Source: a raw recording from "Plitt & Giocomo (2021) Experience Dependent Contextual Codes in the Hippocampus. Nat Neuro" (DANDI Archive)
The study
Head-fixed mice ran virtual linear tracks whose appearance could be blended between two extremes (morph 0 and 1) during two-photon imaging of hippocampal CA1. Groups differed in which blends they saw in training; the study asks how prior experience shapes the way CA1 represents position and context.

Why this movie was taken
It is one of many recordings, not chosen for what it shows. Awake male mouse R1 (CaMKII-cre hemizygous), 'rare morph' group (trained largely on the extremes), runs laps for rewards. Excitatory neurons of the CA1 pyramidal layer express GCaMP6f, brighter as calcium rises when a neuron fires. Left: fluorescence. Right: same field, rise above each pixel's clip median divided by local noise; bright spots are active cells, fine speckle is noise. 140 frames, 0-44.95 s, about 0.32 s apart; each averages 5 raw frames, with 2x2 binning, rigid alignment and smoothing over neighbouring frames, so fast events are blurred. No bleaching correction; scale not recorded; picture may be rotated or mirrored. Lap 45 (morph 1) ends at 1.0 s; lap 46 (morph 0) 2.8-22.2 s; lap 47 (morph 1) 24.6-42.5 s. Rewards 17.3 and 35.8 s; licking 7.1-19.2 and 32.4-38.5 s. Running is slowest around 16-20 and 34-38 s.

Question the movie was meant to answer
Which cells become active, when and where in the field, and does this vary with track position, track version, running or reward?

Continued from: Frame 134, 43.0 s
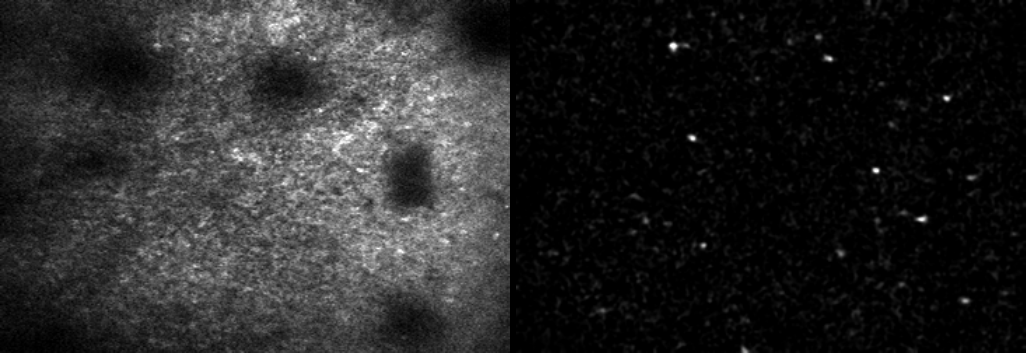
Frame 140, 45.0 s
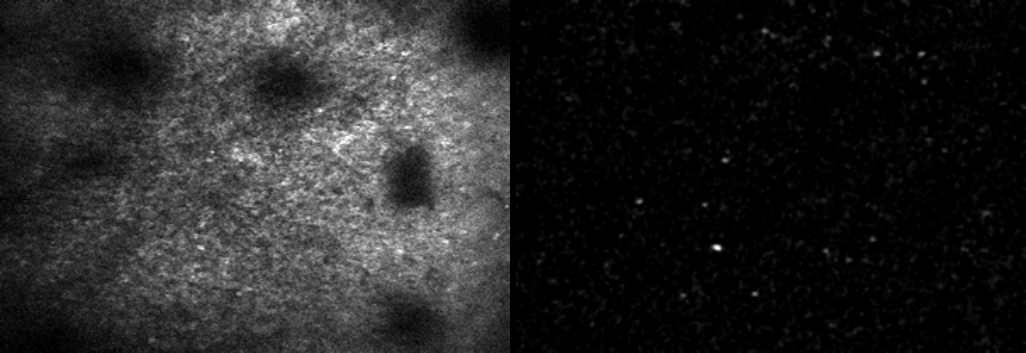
CA1 runs through one more staggered handover in the gap, again repeating cells from earlier gaps, then thins. Most strong cells of 43.0 s fade by 43.3-43.7 s, although one holds its level until 43.3 s before dropping sharply. Replacements overlap: one cell goes from faint at 43.3 s to strong at 43.7 s, is bright in raw fluorescence to 44.3 s, and is still the clearest at 45.0 s, probably after a long burst. The same cell fired at 1.9-2.6 s and 23.3-24.3 s, so it has been active in all three gaps, starting about 1 s after each lap end. Others peak from 43.7 to 44.3 s and are weak by 44.6 s. In one touching pair, the first cell fades as its neighbour rises weakly from 44.3 s, another local relay.

Eight of the seventeen cells active from 43.2 s also fired in the gap after lap 45, in nearly the same order. Sensory, motor or internal distance signals could drive this gap sequence, and the movie cannot separate them.

The thinning to about five clear cells at 45.0 s is not matched at 3.6 and 24.9 s, where eight to ten remained, so a fixed silence after lap end is not supported. Overall, CA1 replays its lap-end and gap patterns after both morph 1 laps, while mid-lap cells on morph 0 and morph 1 differ.

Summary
CA1 pyramidal cells keep a small active set and replace it continually. A cell fires a burst, calcium enters and GCaMP6f brightens, then the signal usually fades within one to a few seconds as others take over. Most are probably place cells driven by CA3 and entorhinal input, with inhibition keeping the rest quiet, but the movie does not show those inputs.

About a dozen scattered cells were active as lap 45 ended (0 s). Strong firing dipped at 3.6 s, then lap 46 on morph 0 ran with about seven clear cells at a time. The set broadened after reward (18.1 s) and collapsed to about three cells at 19.4 s. Lap 47 on morph 1 recruited more, peaking near twenty at 29.4 s and staying near sixteen as the mouse slowed (34.0-34.9 s). Part of its post-reward set lasted to about 39 s. As lap 47 ended and the next gap began (41.3-45.0 s), CA1 repeated the cells, and nearly the order, seen from 0 to 2.9 s.

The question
The movie answers much of this. Active cells are scattered singly and turn over in staggered steps throughout both tracks and the gaps. Place and context both matter. Nine of nineteen cells near the end of lap 47 (41.3-42.1 s) had fired at the end of lap 45, also morph 1, against about one expected; three of 21 did so at the end of lap 46, on morph 0. Twenty cells active at 0-2.9 s fired again at 41.2-45.0 s, typically within 0.2 s of the same delay from lap end. By contrast, laps 46 and 47 shared no more cells at matched positions than chance, as remapping between morph 0 and 1 predicts. One full lap of each cannot exclude unreliable firing, but in two other mice of this group, about half the cells at lap start repeated on the next lap of the same morph and few did across morphs. A handful of cells did fire at similar positions on both tracks. Licking is not required, since turnover was brisk before it began (28.8-31.7 s). The two post-reward groups shared no cells.

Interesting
1. The gap between laps has its own repeatable sequence. Ten of seventeen cells active after lap 45 fired again after lap 47, five after lap 46, and three in all three gaps (1.9-2.9, 23.3-24.3, 43.3-45.0 s). CA1 may be carrying on by distance run, or following the scene change. Confidence is high that cells recur, low for the cause. Vary gap length and running speed, and test whether the following track matters.

2. Post-reward activity behaved differently at two stops. Near 374 cm on morph 0 the set vanished within a second while position hardly changed (18.1-19.1 s); near 318 cm on morph 1 several cells stayed on for about three seconds (36.2-39.1 s). Position alone does not predict this; a reward response, sharp-wave ripples or lingering place firing could. Confidence is low with two rewards. Omit or move rewards, and record the local field potential.

3. Lap 47 engaged about twice as many cells at once as lap 46 over the same 63-245 cm (about 12 against 7). Morph 1 may have more fields here, or the animal's state differed; brain displacement is an unlikely cause before 32 s, when focus was steady. Confidence is low to moderate with one lap each. Compare many laps of each morph at matched speed.

